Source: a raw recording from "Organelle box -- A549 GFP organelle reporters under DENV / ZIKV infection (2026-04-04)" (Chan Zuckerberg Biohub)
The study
Live A549 human lung adenocarcinoma cells, each well carrying one GFP-tagged organelle marker, were imaged in 3D by spinning-disk confocal under three conditions: uninfected, Dengue-virus-infected and Zika-virus-infected. For this marker there is one well per condition and nine fields per well; fields of one well may overlap and are not independent replicates.

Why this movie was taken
It is one field of the Zika well (D3), part of a systematic collection following organelles over time, and was not chosen for what it shows. Left panel: GFP-tagged EDC4, a P-body marker, as a maximum projection that may not span the full cell depth, shown with gamma 0.7; the brightest parts can saturate. Right panel: label-free phase of the same field, one plane. No channel reports which cells are infected. Five frames, at 0, 6, 12, 18 and 24 h after the first; filming began a few hours after virus was added, dose not given. 0.352 µm per pixel. Cells can move, divide or detach unseen between frames. Bleaching, drift and focus are uncorrected.

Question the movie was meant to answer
Do the EDC4 signal and the appearance of the cells change over 24 h in a Zika-exposed well, and if so how, compared with the uninfected and Dengue wells?

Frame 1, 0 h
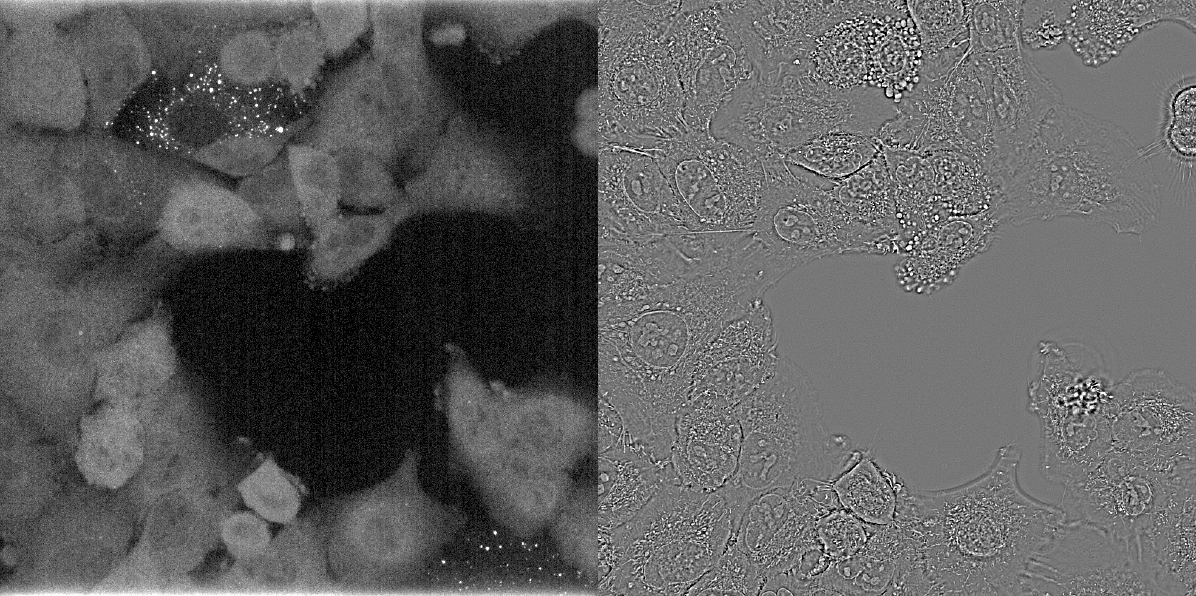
EDC4 is a scaffold of the mRNA-decapping machinery: it helps couple DCP1 to the decapping enzyme DCP2 (PMC9987799) and gathers with them, DDX6 and repressed mRNAs into P-bodies, cytoplasmic condensates that exchange with a soluble pool. Zika virus brings a capped, positive-strand RNA that is translated and copied at the ER. In other work flaviviruses disrupt P-bodies or recruit their proteins (PMC3939463), so the experiment asks whether EDC4 assemblies and cell health change over a day of exposure.

Now, a few hours after virus addition, the A549 cells form a patchy layer of mostly spread cells around open ground, about a quarter of the field. Most hold a diffuse GFP signal, nuclei included, with only rare faint puncta. One upper cell differs sharply, with dozens of bright foci through a cytoplasm roughly a third as bright as its neighbours' or less, around a nucleus free of foci; a second such cell lies at the lower edge. Their EDC4 is probably condensed into P-bodies, whereas the diffuse signal elsewhere may be soluble tagged protein, free GFP or autofluorescence. The uninfected well also holds such focus-rich, dim cells, so uneven tagging explains this mosaic more simply than infection, which no channel reports.

Some cells have beaded, bleb-like surfaces in phase, among them an adjacent pair above the focus-rich cell. Stressed or dying cells look like this, but so can cells still respreading after division, and the uninfected well has beaded cells too. The rounded cell held by thin fibres at the right edge is perhaps dividing.

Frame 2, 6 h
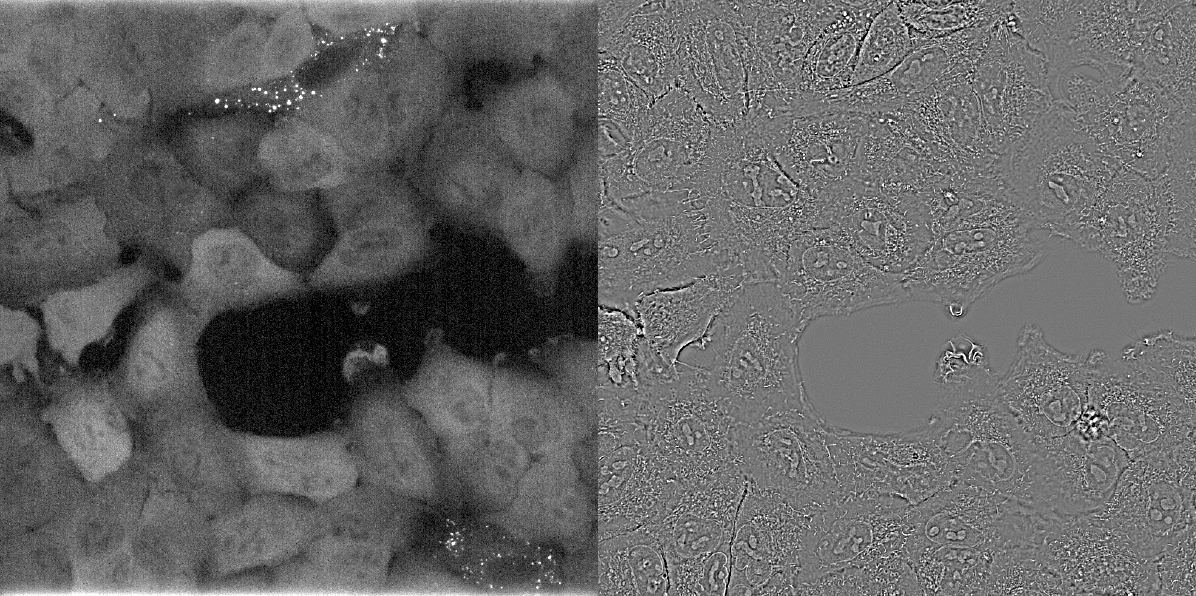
The cells are spreading and moving into open ground rather than collapsing: flat cells now fill much of the upper-right space, and open ground has shrunk from about a quarter to a tenth of the field, with thin, smooth margins. Actin-driven protrusion probably does most of this, with division possibly adding cells. The uninfected well closes its gaps too, so exposure to virus is not needed for it. The beaded upper pair has probably recovered, since two smooth, spread cells with clear nuclei lie in the same place. Most other beaded cells have also given way to flat ones, by respreading or detachment. A refractile clump still sits on the cells beside the gap, and a crumpled remnant in the gap and contracted cells at the left edge suggest some damage continues.

EDC4 foci persist in two places, probably the same cells. The upper one appears stretched thin between neighbours, its foci grouped on either side of a single dim, elongated nucleus, which fits one squeezed cell better than two daughters. Only about half as many of its foci can be resolved, through P-body loss, merging or crowding in the narrower cell. The lower one keeps many foci, with rather more in view. Most other cells remain diffuse, so there is neither wholesale P-body loss nor spreading assembly. The persistent mosaic fits unequal tagging better than a progressing viral effect, but infection remains unmarked.

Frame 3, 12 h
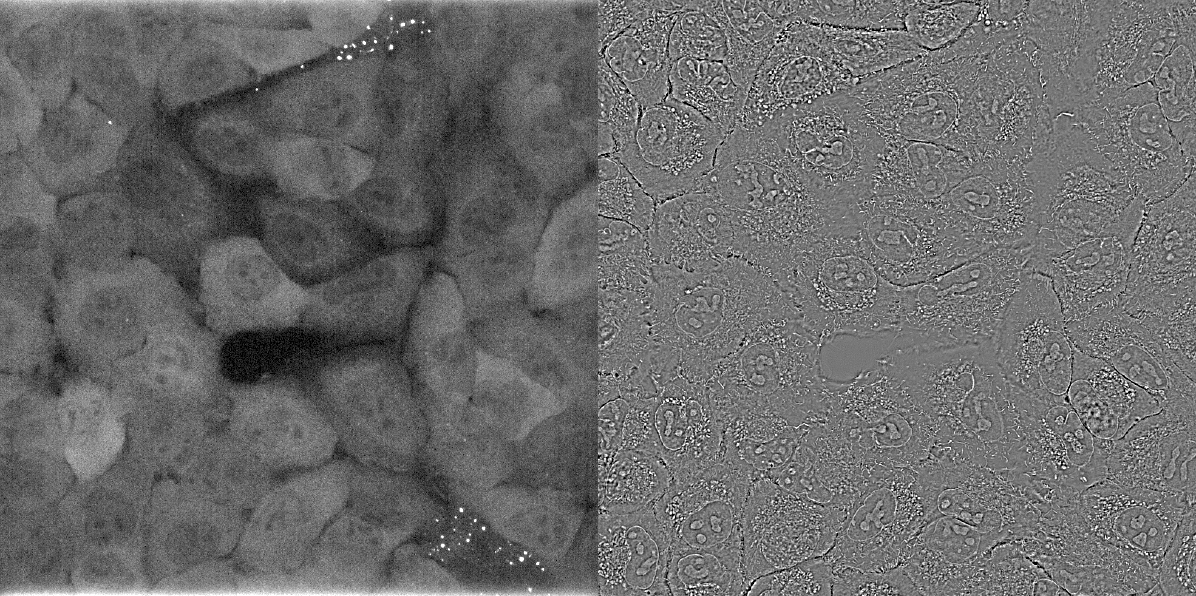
The cells have nearly closed the open ground: sheets from both sides have met along most of it, leaving a small pocket with a narrow cleft, about 1% of the field. Protrusion and crawling probably did most of this, perhaps with added cells from division. The crumpled remnant is gone, and flat cells occupy the left edge where contracted ones lay. With nuclei and nucleoli still distinct in phase, the layer shows no widespread cytopathic effect, though early infection could look like this.

The two EDC4-focus groups persist. The upper cell's foci have again roughly halved in number and lie mostly at one end, beside a long, thin, dim strip with few foci, as if the cell had shifted or been squeezed by its neighbours. The lower group keeps about as many clear foci as before, but more of them are large and bright. P-body growth or fusion could do this, but so could focus or small puncta moving out of the imaged depth. Other cells remain diffuse apart from rare puncta, so EDC4 assembly is not spreading through the layer.

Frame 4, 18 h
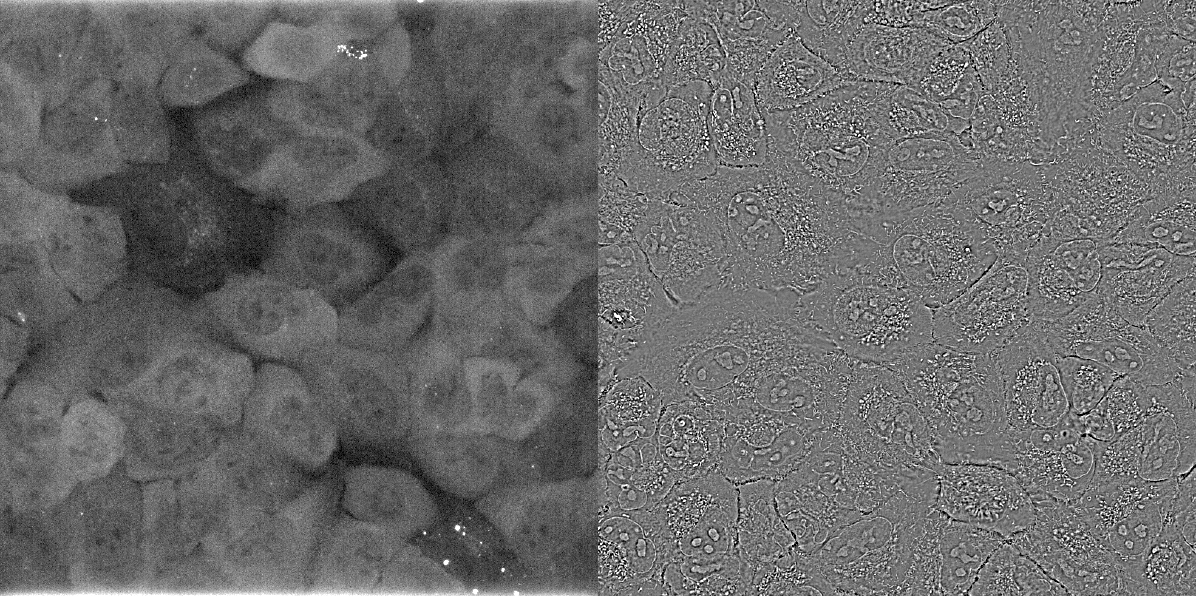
The cells have closed the last pocket: bodies and thin lamellae now cover it, making the layer almost continuous. Crawling and spreading remain the likeliest drivers, and neighbours have shifted enough that individual cells are hard to match across six hours. Nuclei and nucleoli stay distinct in phase, with no widespread rounding or detachment, so Zika exposure has not produced an obvious cytopathic effect here. Many cells do carry coarse phase granules clumped to one side of the nucleus, probably organelles gathered near the centrosome; crowding could do this as well as infection.

The upper EDC4 foci are now mostly packed into one small cluster and the long dim strip is gone, suggesting that the cell retracted or was compressed or overlapped by neighbours. A bright focus right at the upper field edge allows that part of the group has left view. The lower cell remains dim, with far fewer visible foci, some large; fusion or growth of P-bodies is possible, but some foci may lie beyond the field edge or out of focus.

A broad, flat cell left of centre shows weak granules in an unusually dim cytoplasm. They lie in the phase-granular zone on one side of its nucleus and are fainter and less compact than the established foci, so lysosomal autofluorescence is at least as plausible as new EDC4 assembly. Most other cells remain diffuse.

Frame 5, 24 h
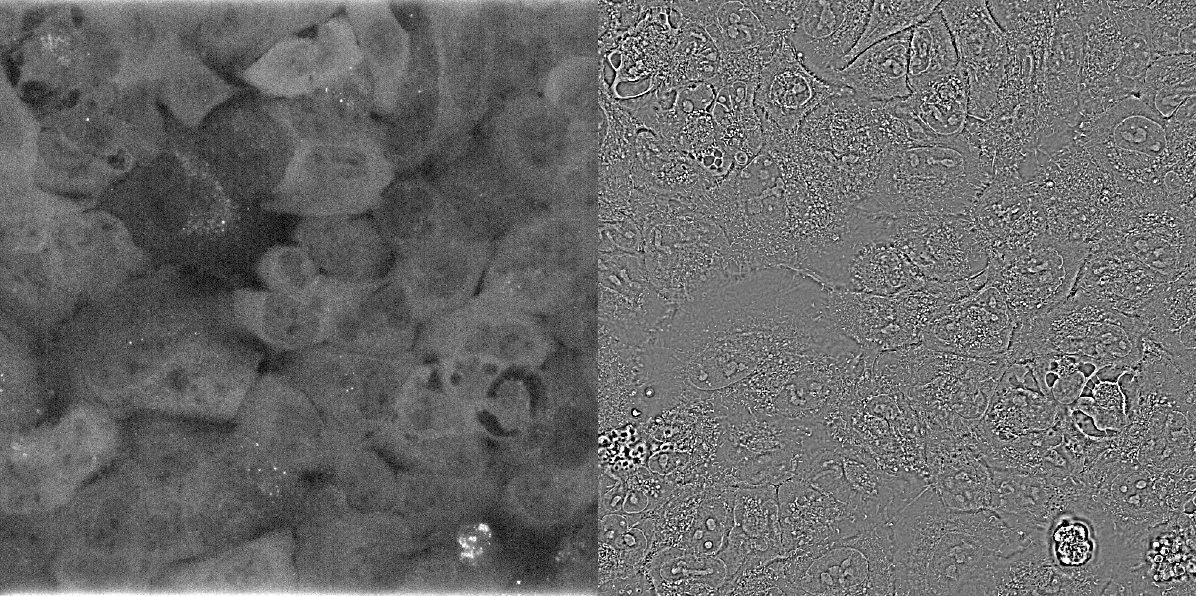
Damage has now appeared in a layer that is otherwise still spread and nearly continuous. Beaded, contracted cells lie at the left edge and lower right. Large GFP-poor spaces, vacuoles or fluid-filled clefts, have formed in the upper-left group and right of centre, where a dark crescent surrounds a rounded body, perhaps a cell enclosed by its neighbour. Zika causes ER-derived vacuolation and death in other work (PMC6971992), but crowding and engulfment of dying cells could also contribute. Three uninfected fields, also closed and imaged the same way, lack such large, refractile blebbed bodies at this time, whereas another Zika field and a Dengue field have them. Crowding or imaging stress alone therefore explains the damage less well than virus exposure, though with one well per condition a well effect remains possible.

The lower EDC4-focus cell has probably rounded up and begun to die: its foci are packed into a small ball that matches a blebbed, refractile body in phase, so their crowding need not mean new P-body assembly. Other blebbed bodies here also look granular in GFP but are dimmer, which supports the match without proving it. The upper cluster has broken up or left view; only a few weak puncta remain nearby, in and around a compact, granular cell.

The dim flat cell's perinuclear granules persist and are brighter, and small puncta dot a few other cells. P-bodies or autofluorescent lysosomes remain possible, and most cells stay diffuse.

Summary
EDC4 helps couple mRNA decapping to P-bodies, condensates that exchange protein with a soluble pool. At 0 h, only two A549 cells in view carried many bright EDC4 foci, in cytoplasm dimmer than their neighbours'; the rest were mostly diffuse, some beaded. From 0 to 12 h the cells spread into the open ground, which shrank from about 25% to 1% of the field, and by 18 h they formed a nearly continuous layer, probably by crawling and spreading with some division. Most early beading had gone by 6 h, and one beaded pair probably respread.

Foci persisted in two areas, probably the same two cells. The upper foci roughly halved every 6 h to 12 h, shifted to one end, packed into a cluster by 18 h and were reduced to a few weak puncta by 24 h. The lower foci became larger at 12 h and fewer at 18 h, then appeared inside a rounded, blebbed, probably dying cell at 24 h. By then vacuole-like spaces and contracted cells had appeared locally, while most of the layer stayed spread and EDC4 assembly had not become widespread.

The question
Partly. Cell appearance changed in a way that differs between wells. It first improved as the layer closed (0–18 h), as it also did in the uninfected and Dengue fields. At 24 h blebbed, refractile, probably dying cells and vacuole-like spaces covered about 2% of this field. Another Zika field and a Dengue field had about 3%, already beginning at 18 h, while three uninfected fields had almost none. That fits virus-linked damage shared by both viruses, but there is one well per condition, fields of a well are not independent, and no marker identifies infected cells.

For EDC4 no consistent change can be assigned to Zika. Bright foci declined in the two cells that had them (0–18 h) and ended in near-disappearance and probable cell death (24 h). A focus-rich cell in an uninfected field kept its foci for 24 h, but these are too few cells to compare, and movement, focus, bleaching or loss from view could contribute. Most other cells stayed diffuse in all three wells, with weak granules or puncta in a few at 18–24 h here.

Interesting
1. The two cells richest in foci had the dimmest cytoplasm (0–12 h), and the uninfected well has cells like them, so infection is not needed. Perhaps tagged EDC4 is mostly condensed there, while other cells' diffuse signal, which also fills nuclei, is free GFP or autofluorescence. The contrast is clear, the cause uncertain. Antibody staining for EDC4 and DDX6, an untagged-cell control and sorting for tagged cells would test it.

2. Large GFP-poor spaces appeared at 24 h, one a dark crescent around a rounded body. This could be virus-induced vacuolation (PMC6971992), cell-in-cell engulfment or clefts around a rounding cell. The spaces are clear; engulfment is a guess. Viral envelope or NS3 staining with ER, lysosome and membrane markers and more frequent 3D imaging would separate these.

3. A dim, flat cell showed granules on one side of its nucleus at 18 h that were brighter at 24 h. They could be lysosomes, or EDC4 assemblies near a viral replication site: in other work Zika replication vesicles cluster on one side of the nucleus in most infected A549 cells by 24 h (PMC13288479). I lean slightly toward lysosomes because the granules are faint and lie in a zone already granular in phase. LysoTracker, off-channel autofluorescence and co-staining for DDX6 and double-stranded RNA would decide.

